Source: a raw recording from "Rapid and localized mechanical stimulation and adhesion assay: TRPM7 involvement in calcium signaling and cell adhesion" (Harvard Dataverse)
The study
The authors built a device that vibrates a soft gel beside a cell with a glass probe, and used it with an adhesion assay to examine calcium signalling in human umbilical vein endothelial cells (HUVECs). One series varies the gel coating; another compares siRNA against the ion channel TRPM7 with non-targeting siRNA.

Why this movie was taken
It is one of many single-field recordings, from the coating series, in the fully coated control condition (20 kPa polyacrylamide, crosslinker-activated, full fibronectin, no siRNA, 37 C). Left: DIC. Right: same field, YPet/ECFP ratio of the Cameleon calcium sensor (higher = more calcium), log scale: blue <=1.5, cyan 2.0, green 2.7, yellow 3.7, red >=5. Brightness follows sensor fluorescence; colour in dim areas is unreliable. 40x widefield; pixel size not recorded (about 0.4 µm, inferred). 21 unevenly spaced frames over 533 s: every 30 s in frames 1-5, a pause from 120 to 225 s, then about 7-11 s apart to 293 s (frame 13), then 30 s. The stimulus (about 207 Hz, probe set about 6 µm from the cell edge, then lifted) falls in the pause; it is not filmed and the probe position is not logged. Channels were smoothed, background-subtracted and aligned; no bleach or drift correction.

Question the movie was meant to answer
Does the calcium ratio in the cell differ before and after the stimulus, and if so when and where?

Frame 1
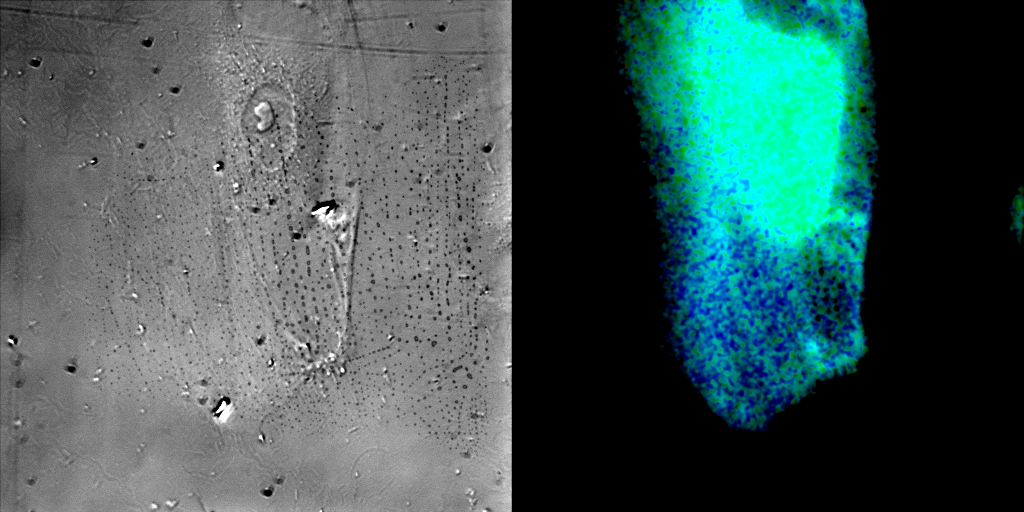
This is a single human endothelial cell spread on a soft gel, which it grips through integrins bound to fibronectin. Those adhesions connect the gel to the actin cytoskeleton, so gel movement can pull on the cell. Endothelial cells normally hold cytosolic calcium near 100 nM by pumping it out across the plasma membrane and into the ER. Mechanical load can raise it by opening membrane channels (TRPM7 is the study's candidate) or by triggering release from the ER. Cameleon reports this: calcium-bound calmodulin folds onto its partner peptide, bringing ECFP and YPet together and raising the ratio. The experiment asks whether vibrating the gel beside the cell changes that ratio.

Before any stimulus, the cell looks quiescent. The ratio is about 2 to 2.5 in the thick body around the nucleus, whose nucleolus is clear in DIC, with no local spike or wave front. The flat lamella away from the nucleus reads mostly 1.5 to 2 but is speckled; it is thin and holds little sensor, so the difference need not be a real calcium gradient. A slightly thicker, ridged corner of the lamella has a finely toothed edge, probably retraction fibres or small protrusions. One frame cannot establish a stable baseline.

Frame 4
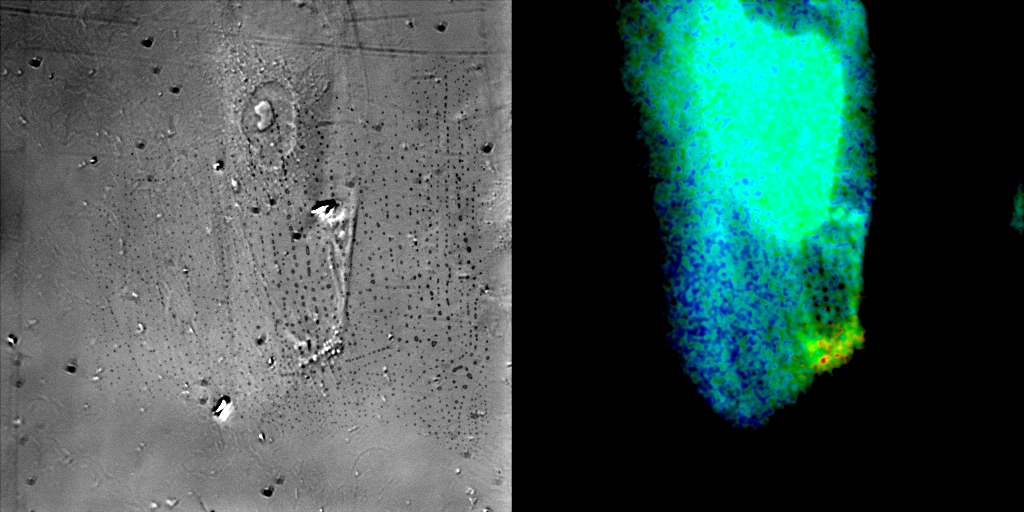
The cell is already active: it produces spontaneous, local calcium rises before any stimulus. By 30 s on the stated schedule, the ridged lamella on one flank had risen from about 2 to between 4 and 5 or more along its edge. The ratio graded down inward to about 2.7 in the adjoining cell body, while the opposite flank stayed near baseline. By 60 s it had recovered, and at 90 s a second, smaller rise (about 3.2 on average, with higher specks) centres on the toothed corner and fades into the lamella beside it. These are coherent changes, well beyond the lamella's speckle.

The gradient suggests a source at or near the edge, with calcium spreading inward as buffers and pumps remove it; sampling is too sparse to show a travelling front. Probably channels opened under the cell's own traction, as Piezo1 flickers do in other cell types (PMC6685976), or ER stores released locally. The corner is also retracting: its outer rim draws in by roughly 3 to 4 µm by 90 s, over fine strands still attached to the gel. Retraction overlaps the rises, but 30 s sampling cannot say which leads. Any response after the stimulus must be judged against this activity.

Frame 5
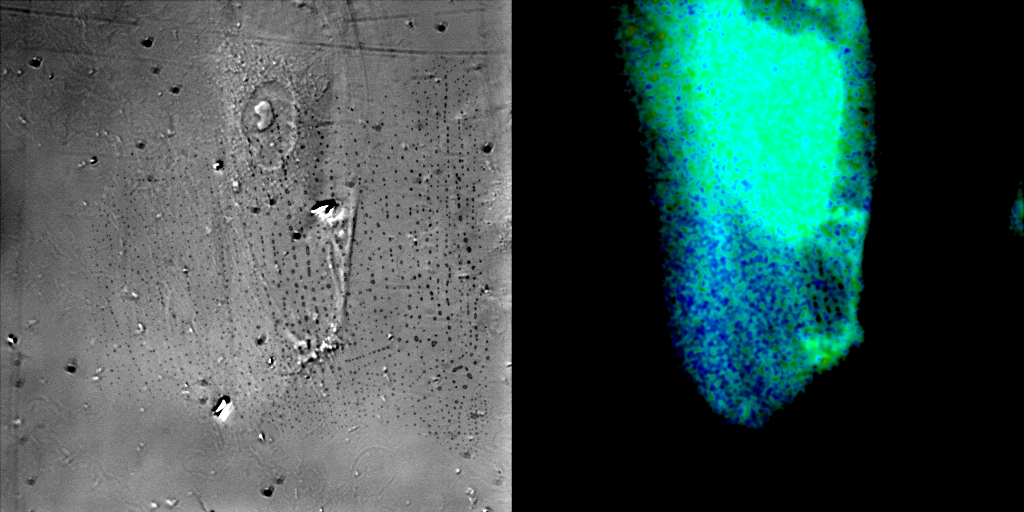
The cell is clearing the second spontaneous rise: calcium at the toothed corner has fallen from a little above 3 to between 2 and 2.7, with one small speck still higher at the rim. The adjoining lamella is back near baseline, and the body around the nucleus stays just above 2, so this rise did not grow into a cell-wide wave. Plasma-membrane and ER pumps, plus dilution into the cytosol, probably remove the calcium once entry or release slows; Cameleon cannot tell these apart. The corner keeps retracting while calcium falls: its margin draws in about another 2 µm in 30 s, and the ridge along the lower flank shifts inward with it.

Contraction outlasting the calcium peak is plausible, because local calcium pulses activate myosin light-chain kinase in migrating cells (PMC4421034), and phosphorylated myosin can stay active after calcium falls. This is frame 5, the last before the unfilmed stimulus, at 120 s on the stated schedule. The pre-stimulus reference is therefore a fluctuating, retracting corner, still slightly raised, beside a steadier cell body.

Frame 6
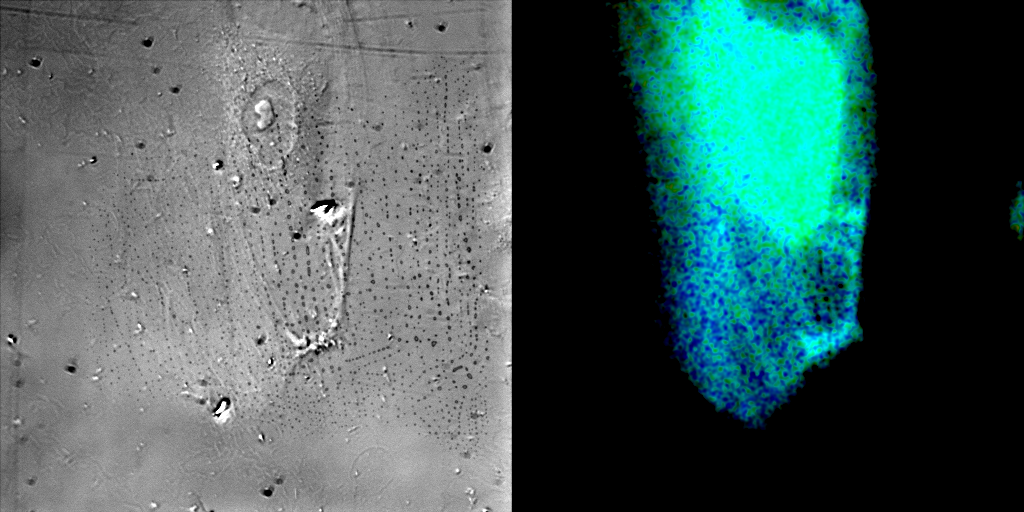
This is the first frame after the stimulus, at 225 s on the stated schedule, and the cell shows no clear calcium response. The body around the nucleus stays just above 2 and the toothed corner has settled to about 2. Only the lamella is raised, by about 4% over its later resting level, which could be the tail of a small response or a background offset in dim sensor. A large rise that vanished during the pause is unlikely if imaging resumed at once: in two of three comparable cells on the same coating, the first frame after vibration shows a local ratio more than doubled, and it stays visibly raised for tens of seconds. In HUVECs such responses need calcium entry, and their spread needs ER release (PMC3203865). A delayed response remains possible.

The corner has meanwhile pulled in, by roughly 2 to 5 µm along its lower margin, and its DIC rim is more compact. Probably actomyosin contraction overcame some of its adhesions, perhaps helped by the earlier calcium rises. Debris on the gel near the lamella's tip has moved about 0.5 µm outward relative to debris farther away, as expected if the cell let go of part of its pull, though the probe could have shifted the gel. The vibration could also have loosened adhesions, but the rim was already retracting beforehand.

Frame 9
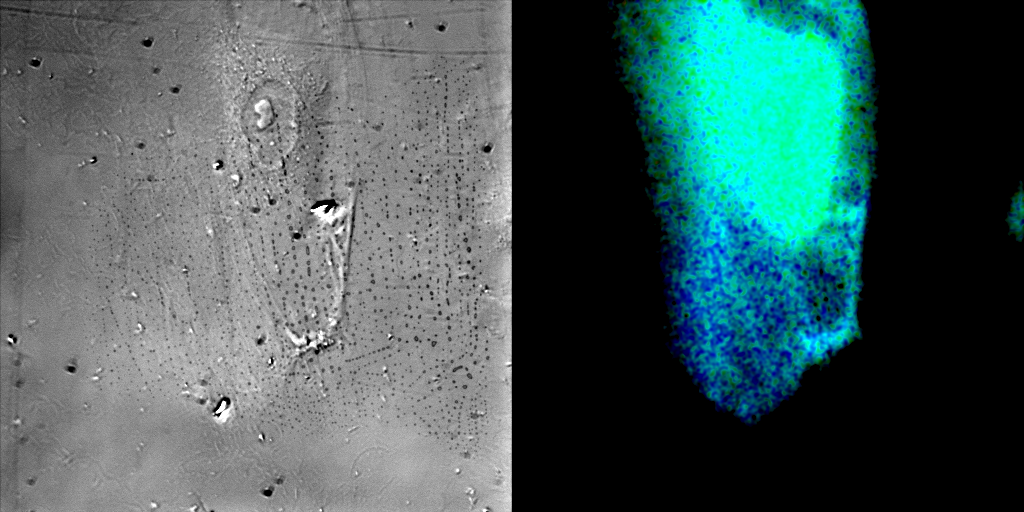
The cell holds calcium at rest through this interval, with no delayed rise or spreading wave. By the stated schedule these frames run from 232 to 251 s at 7 to 10 s spacing, close enough to catch a transient like the earlier ones if it lasted that long. The body around the nucleus stays just above 2 and the toothed corner near 2 or slightly below. The slight lamellar elevation of the first frame after the stimulus has gone by 232 s, so it was at most a faint, brief remnant.

Pumping is evidently balancing entry and leak, and whatever opened channels or stores at the corner before is now inactive. That need not be an effect of vibration: the two spontaneous rises were about 60 s apart, so under 30 s of quiet could be an ordinary gap. The corner goes on retracting at resting calcium. Its margin draws in by another 1 to 2 µm, the ridge on the lower flank shifts inward by about half a micrometre, and a concave notch beside the corner is outlined in DIC as well as in the sensor. Contraction therefore does not need a visible calcium rise at the same moment, although earlier rises could still have primed it.

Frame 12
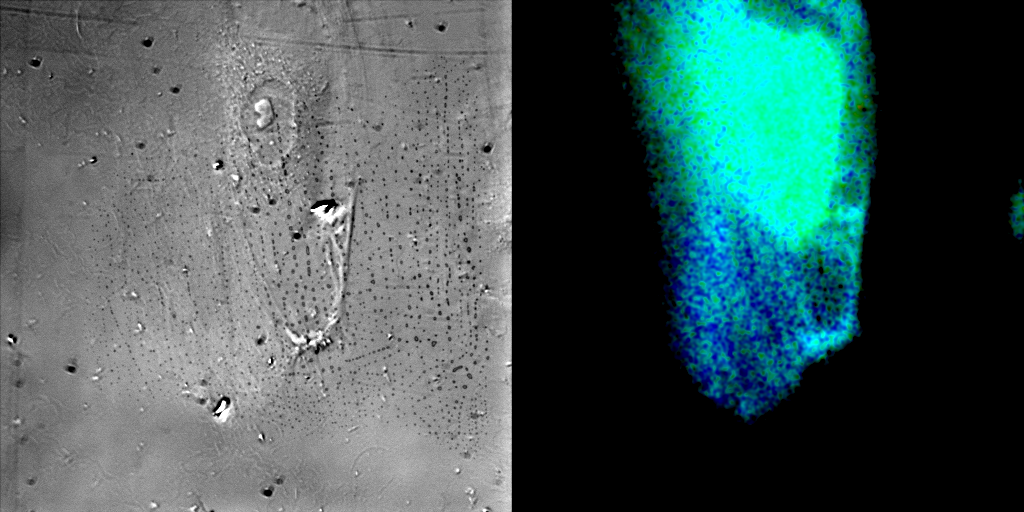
The cell stays at resting calcium, with entry and leak still matched by pumping: the body around the nucleus remains just above 2, the toothed corner stays near 2, and no local rise or wave appears. On the stated schedule this stretch runs from 262 to 282 s, so the observed quiet now lasts nearly 60 s at roughly 10 s spacing. Before the stimulus, the corner was back at baseline in only one frame between its two rises, so this quiet is longer than that gap. The "ordinary gap" reading is therefore somewhat weaker, but two events do not define a rhythm.

The corner is still contracting, more slowly than before: the ridge on the lower flank slides inward by about another 0.4 µm and the corner's margin by up to about 1 µm. The nucleus is also creeping away from the lamella's tip relative to the gel, by roughly 0.7 µm since the last frame before the stimulus. Movement without calcium rises argues against any simple rule that a moving margin opens channels; lower local tension after adhesions released would fit the silence, but that is a guess. Nothing here shows a sustained or delayed response to vibration.

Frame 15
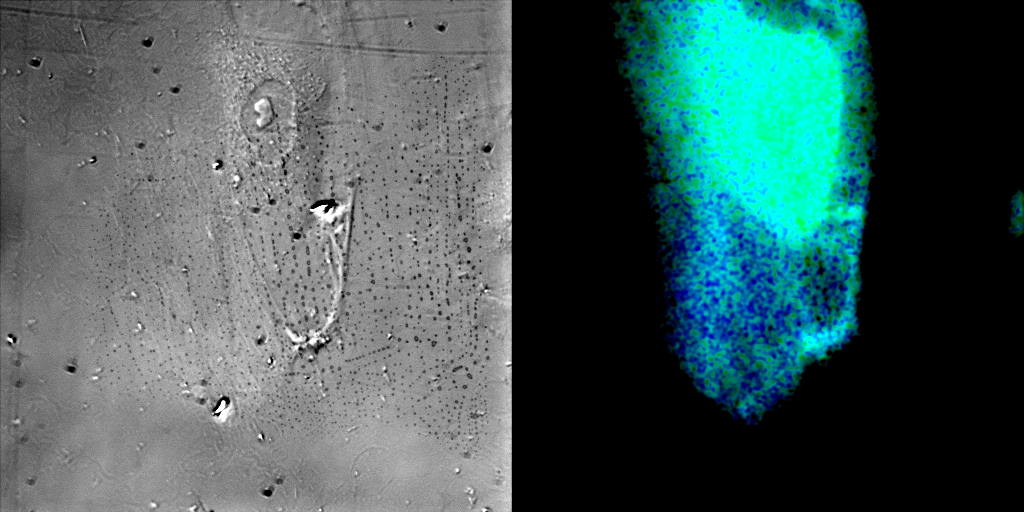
The cell remains at resting calcium, and the source at its corner stays inactive. The body around the nucleus holds just above 2, the toothed corner holds near 2, and the lamella changes only by its usual speckle. On the stated schedule this stretch runs from 293 to 353 s, so the observed quiet now spans nearly 130 s. That is slightly longer than the whole pre-stimulus record, which contained two rises, so the corner has probably become less active rather than merely pausing. Sampling has returned to 30 s intervals after 293 s, however, so a short rise could now fall between frames.

The corner's outer margin has almost stopped, but the ridge behind it has slid inward by about 1 µm since 282 s, so actomyosin is still pulling on a margin that now holds. The nucleus also continues its slow shift away from the lamella's tip. A margin under steadier tension would give mechanosensitive channels less reason to open, but emptied local stores or channel inactivation would also fit. Whether vibration contributed cannot be judged from one cell that was already changing beforehand.

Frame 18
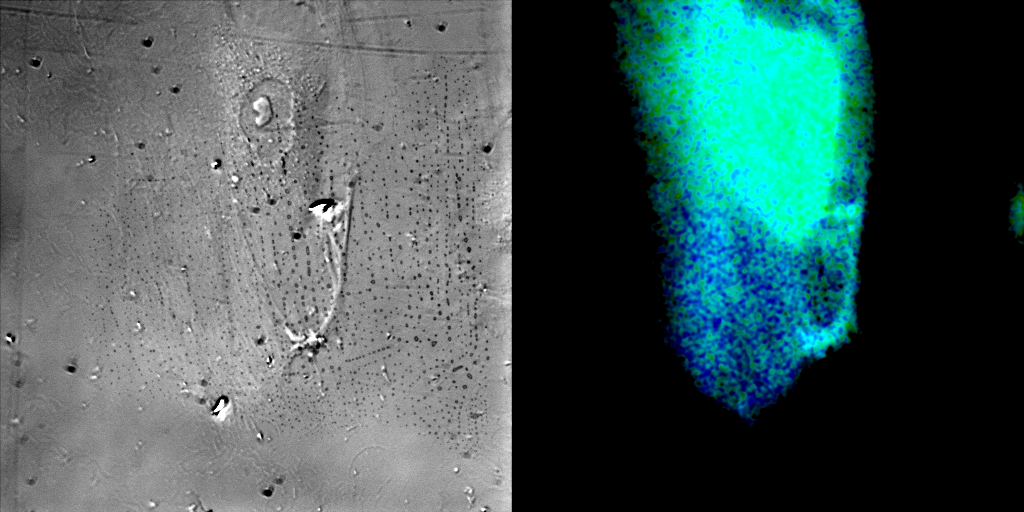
The cell stays at resting calcium and its corner source stays silent, with no local rise or wave. On the stated schedule this stretch runs from 383 to 443 s, so every frame for nearly 220 s after the pause has been quiet, against two rises in the 120 s before it. With samples now 30 s apart, rises as brief as the earlier ones could be missed, but repeated activity of that kind would probably have shown at least once.

The body around the nucleus varies by less than 2% and is no higher than before the stimulus, so the pump-leak balance is steady and there is no delayed response. The sensor shows no lasting drift from bleaching that would hide one. The ridge on the lower flank slides inward by only about 0.6 µm over 90 s, so contraction against the remaining adhesions is slowing. The nucleus keeps moving away from the lamella's tip at about 0.2 µm per minute, which fits slow movement of the whole cell body more than a purely local event at the corner.

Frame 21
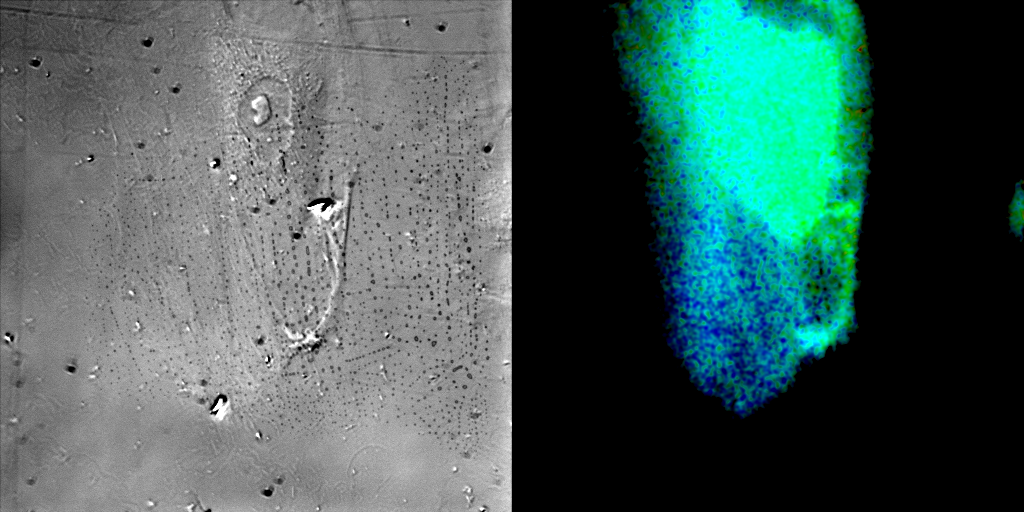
The cell has started a third local calcium rise, on the same ridged flank that was active before the stimulus. The ratio there stayed near 2 until the last 30 s interval. In the final frame it averages about 2.4 and reaches about 2.6 along the flank, with higher specks, strongest between the nucleus and the corner. The adjoining side of the cell body is slightly higher, from 2.2 to 2.3, and a weaker rise runs along the flank beside the nucleus. The toothed corner changes little, and the opposite flank shows no comparable rise. The change is coherent and one-sided, unlike speckle or bleaching.

The suggestion that this source had become less active now looks weaker: it was silent, but could still fire. Edge channels or local ER release remain the candidates. The lower ridge moves inward by only about 0.4 µm in these 90 s, its slowest stretch since the stimulus, so no burst of retraction accompanies the rise. Beginning about 300 s after the pause ended and lying on the flank active before it, it is more likely spontaneous than a delayed vibration response. The recording ends before its peak or recovery can be known.

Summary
This single endothelial cell grips its gel through integrin adhesions coupled to actin. It keeps cytosolic calcium low because pumps offset entry and release, and Cameleon reports the balance. Times here follow the stated schedule; lengths use the inferred scale.

The cell was not quiescent. At 30 s calcium rose along one ridged flank from about 2 to between 4 and 5 or more, grading inward, and recovered by 60 s. A smaller rise (about 3.2, with higher specks) centred on that flank's toothed corner at 90 s and was fading at 120 s. The corner was retracting throughout and had drawn in by up to about 9 µm by 225 s, probably through actomyosin contraction.

In the first post-stimulus frame, at 225 s, calcium was at rest apart from a lamellar elevation of about 4% that was gone by 232 s. It stayed at rest through 503 s, with the body just above 2 and the corner near 2. Retraction continued, ever more slowly. A third rise, averaging about 2.4, appeared on the same flank at 533 s. Membrane channels and ER release both remain possible sources.

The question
The movie answers this for what was filmed. Calcium changed more before the stimulus than just after it: the flank or corner was raised in frames 2, 4 and, weakly, 5, whereas frames 6 to 20 (225-503 s) show no clear local rise or wave. The body is no higher afterwards. Two of three comparable cells on the same coating show a strong local rise in their first frame after vibration, still visible tens of seconds later, so a response of that size should have been seen here. Earlier work with a similar device found responses in all its control HUVECs, 80% global and 20% local (PMC3203865). This cell is therefore an apparent non-responder, unless a small or very brief response was missed; the faint lamellar elevation at 225 s could be such a remnant or a background offset. Frame 21 (533 s) shows a rise on the previously active flank. It came about 300 s after the pause and looks more like renewed spontaneous activity than a response. One cell without a sham cannot show whether vibration caused the quiet, and the unlogged probe position rules out relating the flank to the stimulus.

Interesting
First, the clear rises share one flank, suggesting a local cluster of channels or ER release sites. I am fairly sure of the location but not the mechanism. Fast imaging with external calcium removed, then with IP3 receptors blocked or stores emptied, would separate entry from release.

Second, the corner retracted fastest while calcium was active, kept moving at resting calcium, and was slowest when the third rise began. Calcium may have primed contraction, or tension may have opened channels, but the two are not locked together. Confidence in a link is low. Traction force microscopy with simultaneous calcium imaging, plus myosin inhibition or local calcium uncaging, would test direction.

Third, measured against debris on the gel, the nucleus moved about 1.4 µm away from the lamella's tip by 533 s, almost all of it after 120 s, and the tip's sensor margin retreated by about 4 µm. This suggests slow migration with that end as the rear. I am fairly confident of the nuclear shift, less of the dim tip, and cannot say whether vibration started it. Longer imaging with a sham-probed control, registered to beads beneath the gel, would decide.

